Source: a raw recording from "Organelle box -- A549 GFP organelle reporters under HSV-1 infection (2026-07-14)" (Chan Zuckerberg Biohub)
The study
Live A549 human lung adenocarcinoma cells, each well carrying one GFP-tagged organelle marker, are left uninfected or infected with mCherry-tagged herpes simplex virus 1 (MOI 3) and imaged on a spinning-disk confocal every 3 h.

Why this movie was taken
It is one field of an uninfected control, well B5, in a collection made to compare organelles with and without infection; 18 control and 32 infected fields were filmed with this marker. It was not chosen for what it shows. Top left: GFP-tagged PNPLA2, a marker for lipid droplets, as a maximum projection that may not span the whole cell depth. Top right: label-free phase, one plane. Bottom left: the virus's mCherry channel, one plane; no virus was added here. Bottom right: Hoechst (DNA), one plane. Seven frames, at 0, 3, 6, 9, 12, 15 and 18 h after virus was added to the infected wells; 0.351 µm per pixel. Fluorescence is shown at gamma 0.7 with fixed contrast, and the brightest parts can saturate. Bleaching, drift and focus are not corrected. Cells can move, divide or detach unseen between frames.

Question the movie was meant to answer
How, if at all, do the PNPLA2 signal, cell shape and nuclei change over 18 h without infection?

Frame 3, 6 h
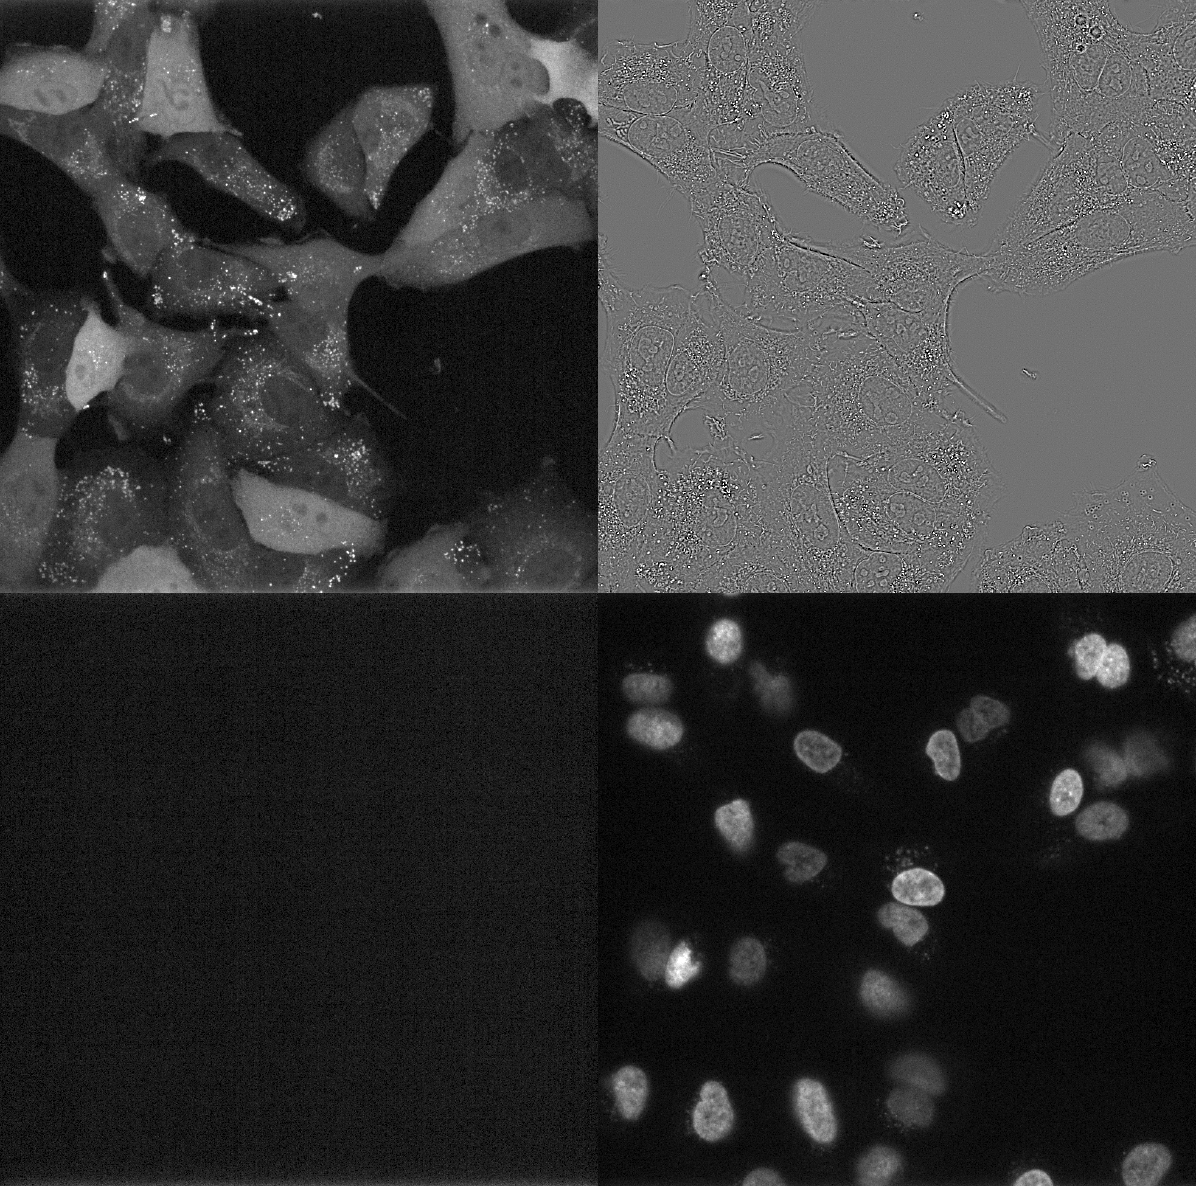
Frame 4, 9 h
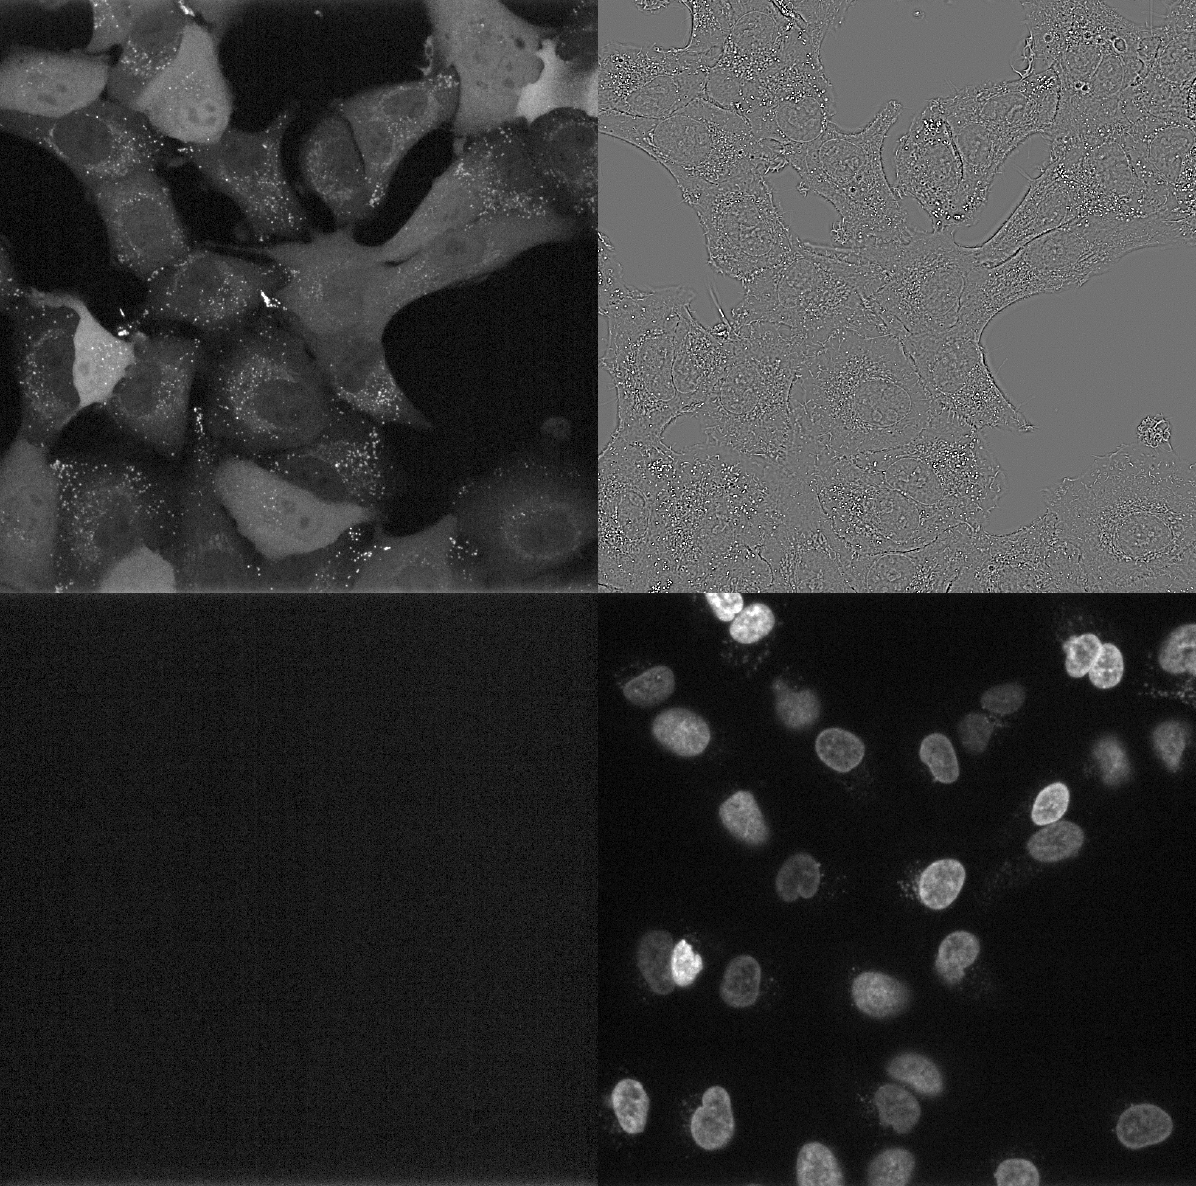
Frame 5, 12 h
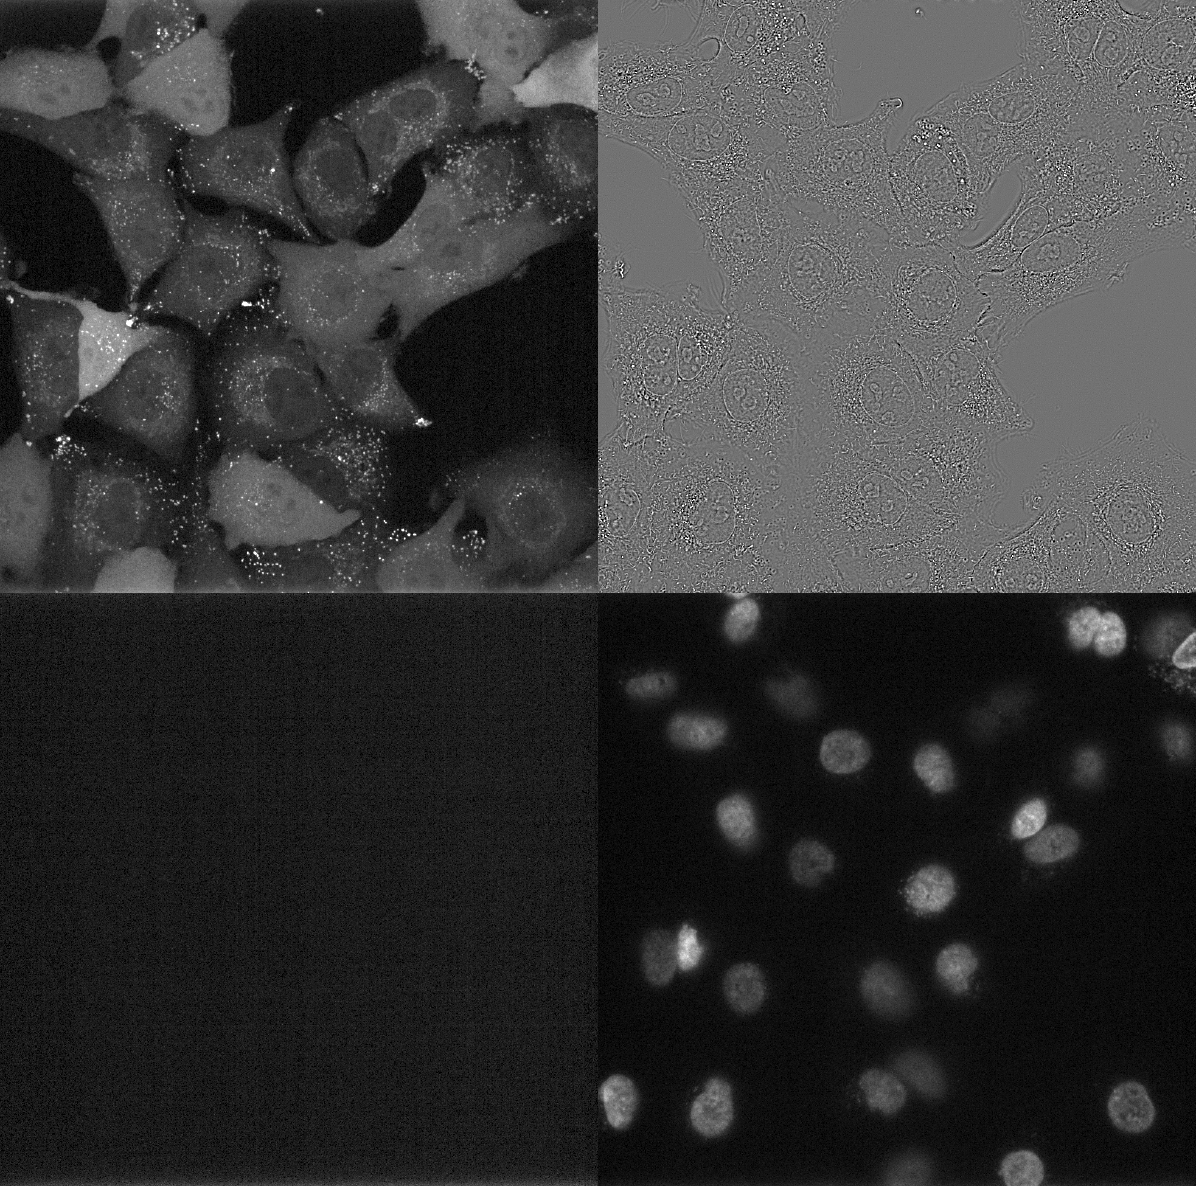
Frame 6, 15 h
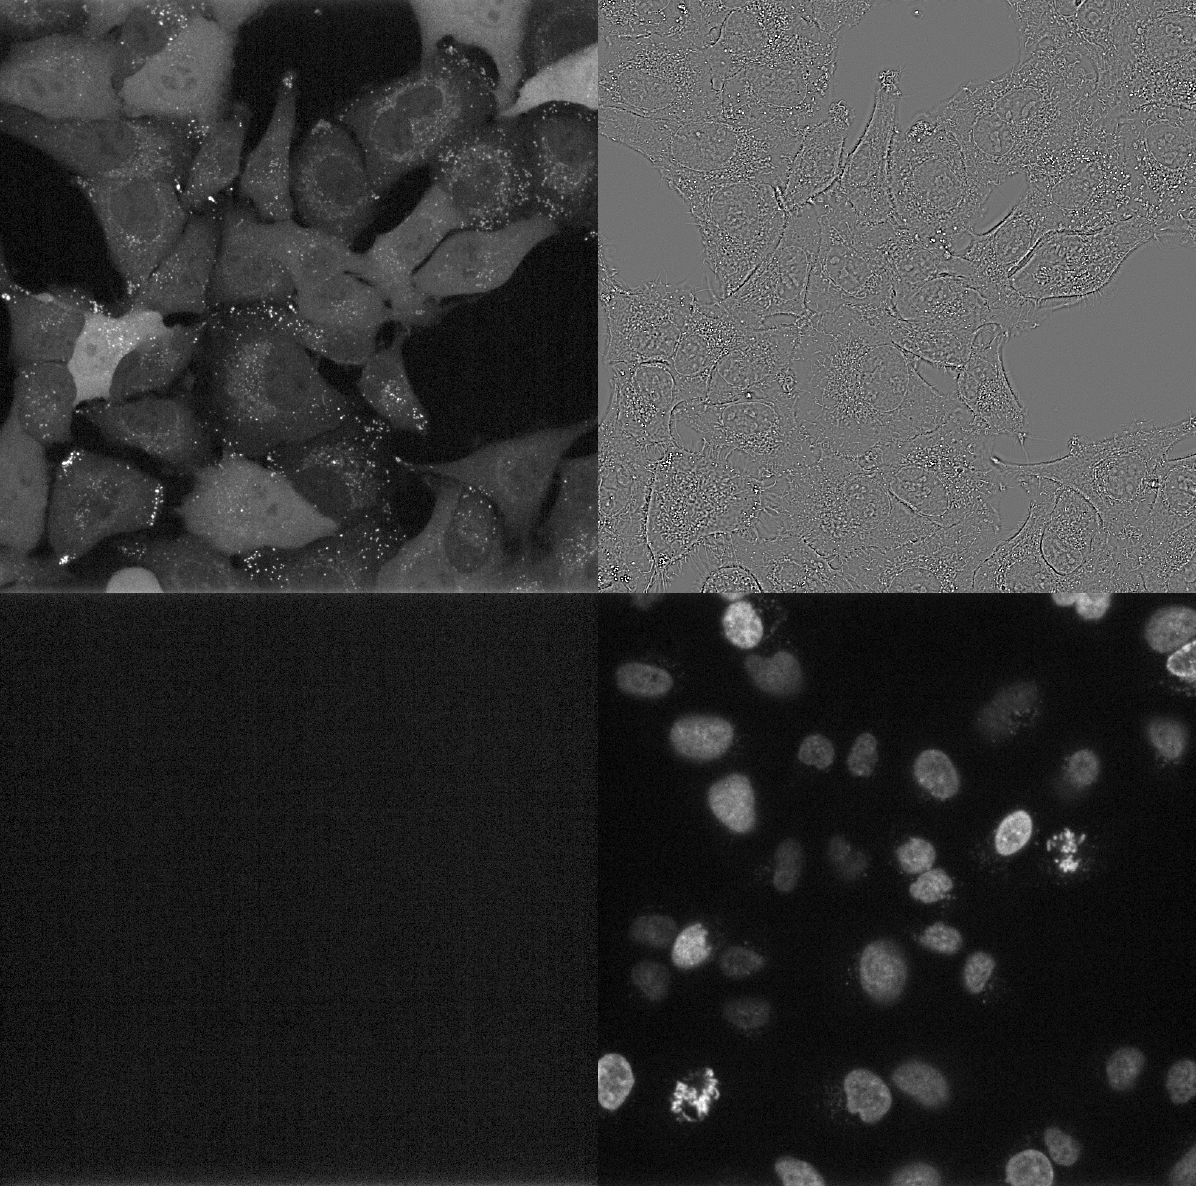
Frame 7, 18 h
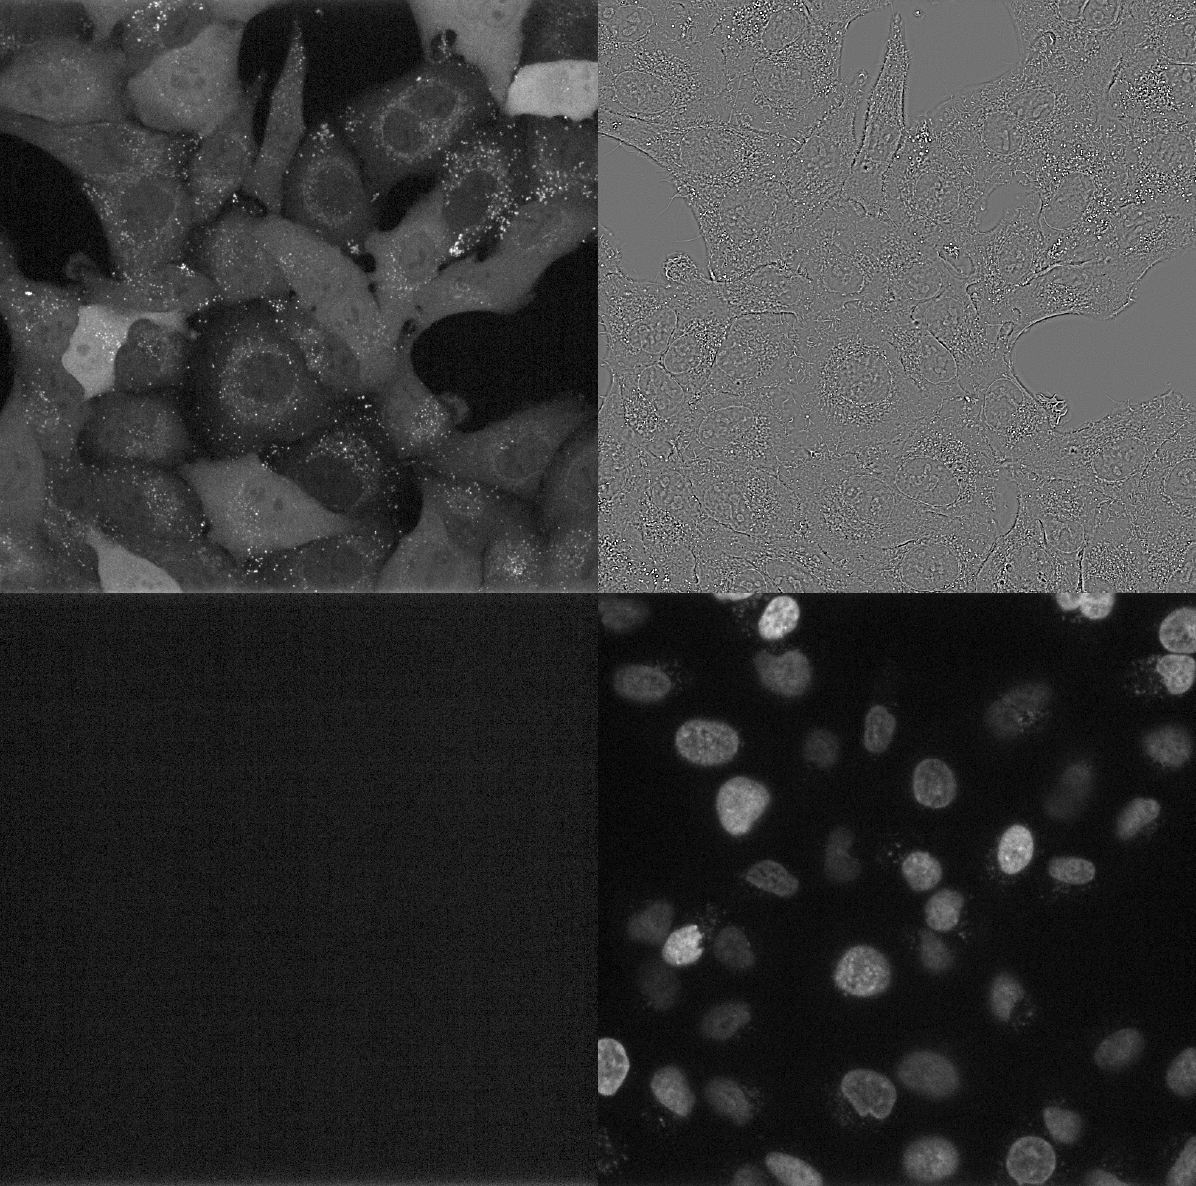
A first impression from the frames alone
A lull and then a burst of divisions suggests partial cell-cycle synchrony in untreated wells. Frames: only one mitosis is captured from 0 to 12 h, then six or seven nuclei are replaced by pairs between 12 and 15 h while two more cells hold condensed chromatin. The earlier notes report the largest nuclear gain in this same interval in other control fields. Inference: synchrony from plating or a medium change, or release from a temporary G2 delay caused by Hoechst plus light or by the start of imaging. Established knowledge: Hoechst with short-wavelength light can damage DNA and delay the cycle. A cycle wave in controls would confound infected wells at 12-18 h.

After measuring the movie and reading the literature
A late cluster of divisions in one field
In one field of uninfected lung cancer cells one nucleus divided in the first 12 hours and seven divided in the next three, but three other uninfected fields did not clearly repeat this pattern.

The tests that would show a wave across the untreated wells were either impossible here or did not support it. Only four of 18 control fields could be opened, there is no dye-free or shifted-start well, and without the field that prompted the idea the division rate is compatible with flat (p = 0.20 to 0.39).

What is seen is a real late cluster in one field. By eye, completed mitoses per 3 h are 0, 1, 0, 0, 7, 2. Seven nuclei single at 12 h are pairs at 15 h, and the GFP panel agrees. Two more condensed nuclei become pairs by 18 h. The 12 h frame is soft, yet the seven parents are clearly single. Hoechst is one plane, so nuclei can leave focus, and GFP is a maximum projection in which cells can overlap. These can shift single calls and raw counts, but seven matched parent-and-pair changes with small daughters are unlikely to come from them. The early mitosis seems to leave a binucleate cell.

The other fields are uneven: B_5_6, same well, 0, 3, 1, 2, 4, 2; A_5_3 0, 1, 1, 0, 3, 0; A_5_0 0, 0, 1, 1, 1, 3. B_5_6 shows no lull. In none of the three is 12-15 h the largest automatic gain; summed, they gain most at 9-12 h, contrary to the first reader's note. On the other side, their last six hours hold 13 of 23 divisions (p = 0.04 to 0.05), and no division was completed in 0-3 h in any of the four fields.

Whether the early low or the late peak is odd depends on an unmeasured doubling time. At 24 h, 49 early divisions are expected and 11 were seen, and the peak is ordinary (15 against 14). At 60 h, which fits the 33 divisions overall, the early deficit is modest (11 against 19.5) and the peak is high (15 against 5.6).

I favour a local cluster, sharpened by chance and field choice, over a possible mild upward drift. A shared slow start is the main rival. A Hoechst-and-light G2 delay is known for a related dye (PMC5962532), but cells divided at 3-6 h here and no cause was tested. The record gives no dose or plating time. Infected fields cannot time it.

Useful residue: use time-matched controls. A blind count of all 18 control fields would decide.

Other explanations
1) Shared slow start (plating, medium change, dye or stage handling) with later recovery: about 35%. For: 11 divisions in 0-12 h, where an assumed 24 h doubling predicts 49; 15 in 12-15 h, where it predicts 14. Against: that comparison depends on the assumed doubling; the 33 divisions in 18 h fit about 60 h (31 expected), and then the early deficit is modest (11 of 19.5, p = 0.03) and the 12-15 h peak is the excess (15 of 5.6). Automatic gains in the other fields peak at 9-12 h. 2) Hoechst-plus-light G2 delay and release: about 10%. For: DNA dyes can do this; one possible failed cytokinesis. Against: mitoses at 3 and 6 h under the same protocol; repeated exposure should not relieve it; no dye-free or unexposed control, G2 marker or damage marker. 3) Kin cells dividing together: part of the local-cluster reading. The 9 parents are not nearer neighbours than random nuclei (p = 0.44), though their mean separation is a little smaller (90.5 against 111.6 µm, p = 0.054); lineage before 0 h is unseen. 4) Blur, projection or immigration making false pairs: about 5%.

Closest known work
PMC5962532 (opened by passages), the nearest: SiR-Hoechst at 1 µM lowers mitotic entry by over 40% during 18-19 h imaging and delays S/G2 in RPE1 and U2OS. Same: DNA dye, film length, few early mitoses. Different: dye, cell lines, dye-free controls; no release burst in the passages read. PMC11468280 (opened by passages): Hoechst 33342 from 57 nM lowers proliferation in long imaging and it cites G2/M arrest at 5 µM; same dye, other cells, no burst described there. PMC6303304 (abstract only): sister-cell correlation in cycle time. What is left as new is only the timing in this field, which is not established for the experiment.

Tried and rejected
Tests the claim needs that could not be run: all 18 control fields (5-movie limit), dye-free or low-light wells, shifted imaging start, FUCCI, damage marker. Run and came out against: removal of the discovery field (p = 0.20), automatic gains in the other fields, fixed-doubling model (result changes with doubling time), neighbour clustering (p = 0.44). Nuclear area as cycle clock: parents overlap non-dividers, and spreading confounds it. DNA content: not attempted with single-plane Hoechst. Infected fields as timing control: nuclei are remodelled. Divisions were counted by one unblinded reader, with low and high counts. Independence of divisions is assumed in all p values.

